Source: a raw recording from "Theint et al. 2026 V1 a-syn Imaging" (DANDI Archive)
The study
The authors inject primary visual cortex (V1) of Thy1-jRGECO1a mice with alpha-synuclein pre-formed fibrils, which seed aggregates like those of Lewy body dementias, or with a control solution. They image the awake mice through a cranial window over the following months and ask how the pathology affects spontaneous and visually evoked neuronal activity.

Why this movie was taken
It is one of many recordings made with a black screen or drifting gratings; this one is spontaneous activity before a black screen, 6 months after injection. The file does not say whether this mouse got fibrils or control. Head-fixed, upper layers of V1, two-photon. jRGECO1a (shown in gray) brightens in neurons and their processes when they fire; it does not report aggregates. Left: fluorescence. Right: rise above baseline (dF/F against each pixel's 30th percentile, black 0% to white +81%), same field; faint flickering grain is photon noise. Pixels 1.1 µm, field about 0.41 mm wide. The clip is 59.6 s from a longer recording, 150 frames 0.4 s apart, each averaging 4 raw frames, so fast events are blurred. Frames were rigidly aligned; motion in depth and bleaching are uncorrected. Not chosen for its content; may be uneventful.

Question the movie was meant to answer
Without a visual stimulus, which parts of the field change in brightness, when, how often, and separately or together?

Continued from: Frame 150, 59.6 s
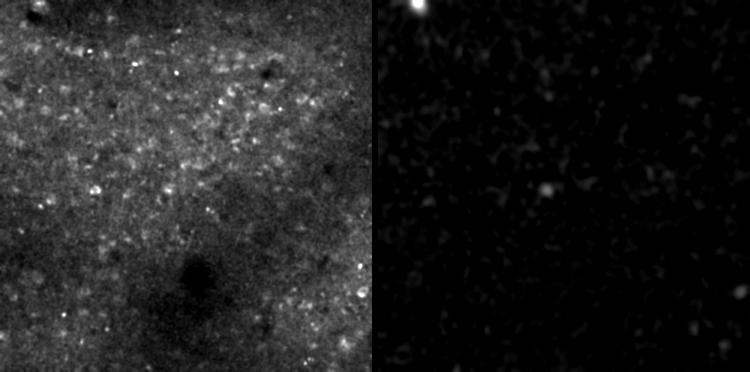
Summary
In awake mouse V1, pyramidal neurons combine recurrent, thalamic and arousal-related input; spike bursts admit calcium, which brightens jRGECO1a until it is cleared. Here, sparse somatic transients rode on a neuropil signal that rose and fell across the whole field within 0.4-1 s. One right-of-centre neuron was strongly active at 0.0-0.4 s. Scattered cells and loose groups followed, notably at 15.6-16.0, 20.8 and 30.4 s, with near silence at 13.6, 24.4, 27.6, 30.8-32.0 and 34.4-36.0 s, apart from a few quiet-time cells. Excitability was high at 33-34 s and through most of 37-45 s: central, left-edge and lower-left neurons saturated together at 38.0 s, then upper-left, right-edge, central and vessel-side cells in turn until 44.0 s. Further episodes came at 47.2, 52.0, 55.2 and 58.8 s, separated by lulls including 46.0-46.4 and 57.2 s. Shared drive probably set excitability while local input selected cells. Stationary puncta kept their contrast while the diffuse signal around them rose by about a fifth, so movement in depth or laser changes are unlikely to be the main cause; small shifts remain possible. No travelling wave was seen at this frame rate.

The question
The movie answers largely. About 60 sites across the field brightened by more than 38% at least once; 37 did so only once. Most of these strong transients lasted one or two frames (0.4-0.8 s). Some were alone, as at 21.6, 42.4 and 53.6 s; others rose in loose, staggered groups, clearest at 38.0 and 52.0 s. A few cells recurred: the central neuron about twelve times, the upper-left, upper-central and top-edge neurons about ten each. Neuropil peaks came irregularly, roughly every 2-7 s, and all quadrants changed together. More cells were active when neuropil was high (correlation about 0.7), but single cells also fired in its lulls. Exact spike rates and synchrony below 0.4 s remain unknown because of averaging. One animal of unknown treatment cannot show an effect of pathology.

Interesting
1. A few neurons, especially the central and upper-left ones, were repeatedly active while most visible somata fired once or not at all. They may be more excitable or more strongly driven. Confidence is high for recurrence in this minute, low for cause. Tracking them across sessions, with targeted recording and aggregate staining afterwards, would test this.

2. During raised-neuropil episodes, different cells saturated: central, left-edge and lower-left at 38.0 s, but two upper cells at 52.0 s. Shared state may permit firing while local input selects the ensemble. Confidence is high that membership varies, low for the mechanism. Faster imaging with pupil and running measurements, compared with shuffled event times, would test it.

3. The upper-central neuron fired about ten times, almost always when the neuropil was low, and fell silent as it rose (correlation about -0.4, beyond every time-shifted comparison); the lower-right pair behaved similarly but less often. Such cells may be inhibited in the shared active state. In darkness, about a tenth of excitatory V1 neurons are less active during running (PMC5030095). Confidence is moderate for the pattern, since one soma shifting in depth could mimic part of it, and low for the cause. Longer recordings with running and pupil measures and a calcium-insensitive reference fluorophore would test it.

